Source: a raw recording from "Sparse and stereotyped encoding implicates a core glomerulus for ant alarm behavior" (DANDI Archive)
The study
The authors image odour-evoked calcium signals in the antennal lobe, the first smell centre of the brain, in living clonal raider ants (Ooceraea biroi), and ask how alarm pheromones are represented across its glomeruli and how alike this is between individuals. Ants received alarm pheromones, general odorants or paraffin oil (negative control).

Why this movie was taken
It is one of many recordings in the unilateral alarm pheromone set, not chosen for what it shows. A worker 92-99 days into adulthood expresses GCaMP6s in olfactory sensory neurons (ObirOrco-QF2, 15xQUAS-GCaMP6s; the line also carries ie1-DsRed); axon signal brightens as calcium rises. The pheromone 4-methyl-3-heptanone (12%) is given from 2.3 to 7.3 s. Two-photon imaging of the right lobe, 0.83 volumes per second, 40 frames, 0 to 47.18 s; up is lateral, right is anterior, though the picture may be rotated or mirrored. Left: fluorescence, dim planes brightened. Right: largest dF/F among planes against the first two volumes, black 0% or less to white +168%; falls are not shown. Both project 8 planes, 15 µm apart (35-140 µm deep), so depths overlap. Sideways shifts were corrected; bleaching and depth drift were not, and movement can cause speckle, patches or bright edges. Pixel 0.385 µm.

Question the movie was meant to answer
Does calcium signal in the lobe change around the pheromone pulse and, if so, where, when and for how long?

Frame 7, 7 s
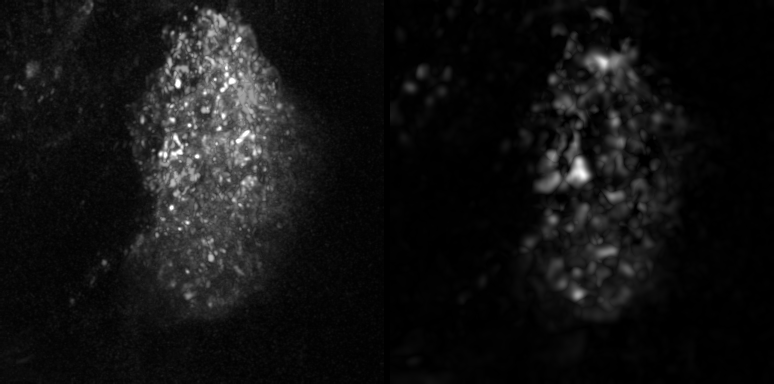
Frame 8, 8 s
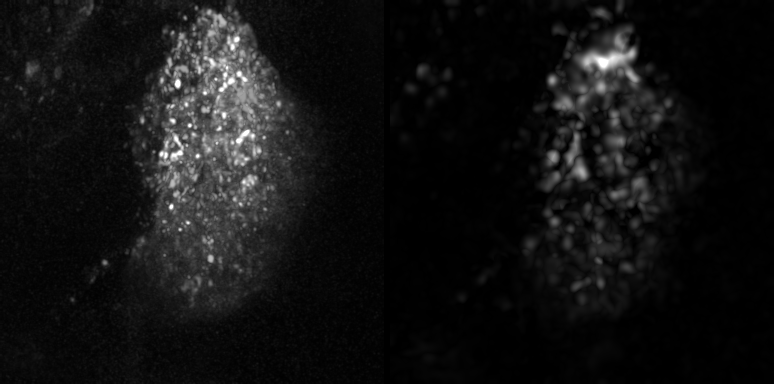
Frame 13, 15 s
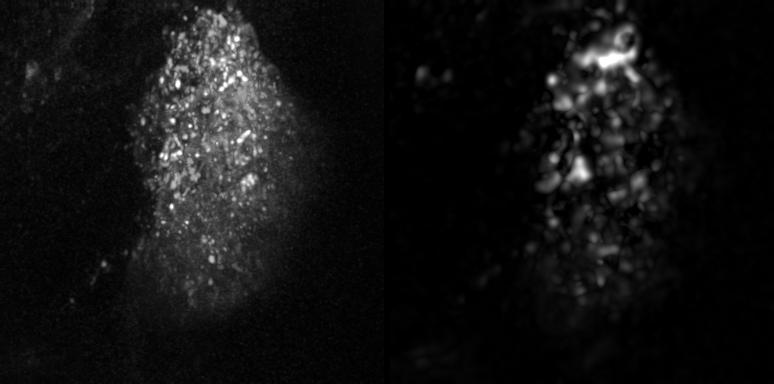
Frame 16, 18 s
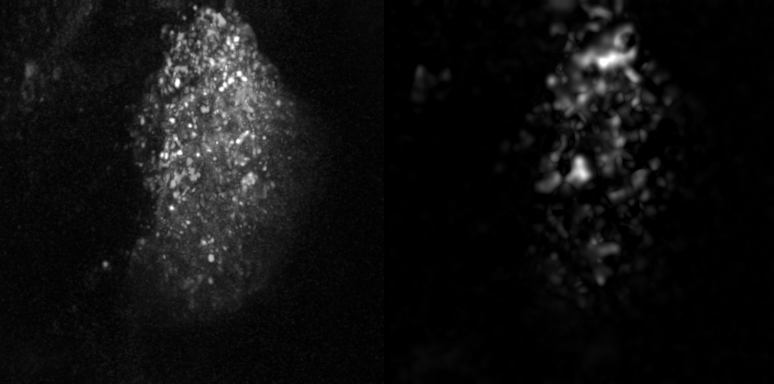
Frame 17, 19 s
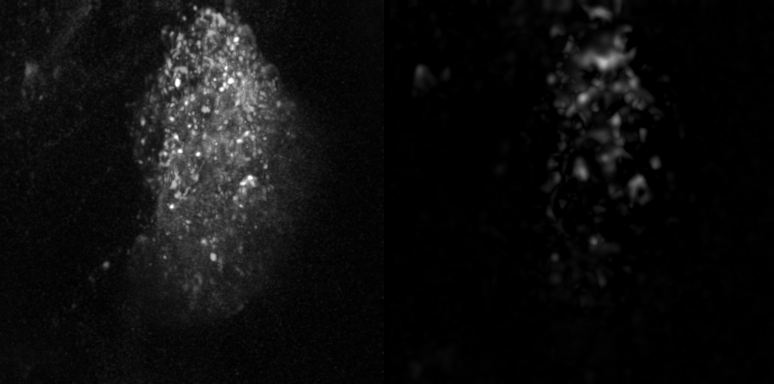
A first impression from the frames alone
One glomerulus stays active about 20 s beyond a 5 s pheromone pulse. Frames: a faint arch appears at 7 s, is distinct by 8-10 s and holds. It is a full ring at 22-27 s, looking fullest at 25 s, then fades to a C, a hook and a remnant by 33-35 s. It survives depth jumps at 22, 23 and 24 s. Knowledge: slow GCaMP6s decay alone would give a falling tail after the valve closes, not a long plateau. Inference: sensory drive or terminal calcium probably outlasts the pulse. Lingering ketone is the simplest cause, but prolonged firing or slow calcium extrusion in this receptor type could keep an alarm signal present after the odour has gone.

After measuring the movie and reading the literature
Alarm-odour response outlasts a five-second pulse
In one ant, nerve endings in one unit of the smell centre stayed bright for about 20 seconds after a 5-second puff of alarm pheromone ended. This happened in two of three trials, the third (the repeat at the same dose) fading early, and lingering odour was not ruled out.

What could not be tested comes first. Ketone at the antenna was not recorded, no paraffin-oil movie was on offer, single planes were not available, and the one equal-dose repeat in this ant lacks the plateau. The cause is therefore open.

What is seen: one glomerulus in one ant stays bright about 20 s after the valve closes. It is an arch at 7-8 s, a ring at 22-28 s and a remnant by 34 s. The lobe flips between two depth states, and most bright patches at 4-18 s come back at 39-44 s without odour, so they are depth artefacts. I compared each frame only with early frames of the same state. The two series meet at 22-24 s. The ring exceeds all 400 control disks from 8.5 to 27.8 s with every disk and reference tried; afterwards it depends on disk size. A plateau ending at 26-27 s fits far better than a single decay. State B has no reference before valve opening, but state A does, and it is raised at 21.8-27.8 s on its own. The observation is confirmed.

The same registered spot responds in 3 of 3 trials of this ant. Long responses occur in 2 of 3: this one and 48%, whose fitted plateau ends earlier, at 17 s. The other 12% trial is above all controls only to about 15 s, and later depth drift makes its tail unreadable. A 48% neighbour looks long in the dF/F panel but does not stand out from controls in the lobe-normalised trace, so I do not count it. The glomerulus could not be matched in the three other ants.

The rise itself is late, at 6-8.5 s, although the valve opened at 2.3 s. Slow arrival and clearance of odour, with slow calcium and indicator kinetics, is the likeliest account, at about 50%. Its weakness is that equal nominal doses gave different time courses. That also counts against a fixed slow receptor. Residual depth error could have lengthened the plateau, and maximum projection could distort it, but neither readily makes the ring.

The source paper could not be opened. The nearest paper opened, the same group's PMC11265976, uses frames 9-14 as peak and sums frames 6-40, so late responses are routine. Fly receptor neurons show prolonged axon calcium (PMC5960692) and prolonged firing (PMC4735300), with lingering odour left undecided in another study (PMC4994068). What remains new is one example with trial-to-trial variation: real, but of a known kind.

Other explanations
1. Prolonged firing or slow receptor termination (about 15%). For: plateau then fall, AICc 43-52 better than exponential in this movie, 16 in 48%. Against: equal-dose repeat has no plateau, so it is not a fixed receptor property. No spikes recorded.
2. Slow calcium extrusion, store release or indicator kinetics alone (about 15%). For: fall with tau 13-14 s is slow. Against: a lone decay does not give the plateau; trials differ.
3. Residual depth error lengthening the plateau (about 15%). For: two depth states; state B lacks a true pre-valve reference; scatter 0.18-0.34; baseline drifts below zero late; eight projected planes. Against: state A, with a true pre-valve reference, is itself raised +0.21 to +0.30 at 21.8-27.8 s; above all 400 controls there for every disk and reference tried. An artefact for the whole signal is under 3%.
4. Trial- or state-dependent persistence, including circuit action on axon terminals (about 5%). For: trial difference. Against: no test, simpler causes remain.

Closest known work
PMC11265976 (opened): nearest; same lab, indicator and odours, late peak window, time series plotted. Differs: averages, 48% or 3%, no ketone plateau claim found.
PMC5960692 (opened by passages): fly receptor-neuron axons show on, off and prolonged calcium responses with PID-checked near-square pulses. Differs: fly; most positive responses fell rapidly.
PMC4735300 (opened by passages): receptor- and odour-specific firing for minutes after a 0.5 s pulse. Differs: spikes, fly Or42b.
PMC4994068 (opened by passages): high doses give sustained fly receptor-neuron firing after the pulse; lingering odour versus intracellular cascades left open, as here.
PMC3226658, PMC6038709 (abstracts only): stores and exchanger shape fly receptor-neuron calcium.
Left as new: only the example, a plateau in one ant glomerulus that varied between equal-dose trials.

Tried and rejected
Measurements against the reading: equal-dose repeat loses its excess after about 15 s; main ring at 29-35 s is not clear with wider disks (rank 0.89-0.92); state-matched baseline falls to about -0.16 late, and a linear drift correction moves half-fall to 35 s, so the end time is uncertain; exponential fits gave offsets at bound.
For the repeat trial, the dF/F panel rebounds at 26-31 s (83-86 of a 151 peak) and is above half-peak until 30.2 s with gaps. Not counted, because depth correlation is then about 0.6 and control disks move as much. By the same token its early fading after about 20 s is also uncertain.
Neighbouring 48% patch: in the lobe-normalised trace never above all controls (highest rank 0.96), though bright in the dF/F panel, so 'a second glomerulus behaves the same' was withdrawn. The 48% panel reaches 255, so its dF/F plateau may be clipped; the lobe-normalised trace is used.
Rejected: disk/annulus ratio in the main movie, which mixed depth states; main-movie dF/F patches that return at 39-44 s; a rank of 0.83 sampled at the hollow centre (190,252), whereas the edge (180,248) was the largest rise in the lobe, 1.50 versus 1.27 next; fits to noisy patches in other ants. A guessed id opened an unrelated article.
Projection: both panels are maxima over 8 of 33 planes, and the dF/F panel takes the largest rise, so it favours rises and can turn depth shifts into signal. It could distort shape and duration, not easily create a ring tied to the pulse at one registered spot in 3 of 3 trials.

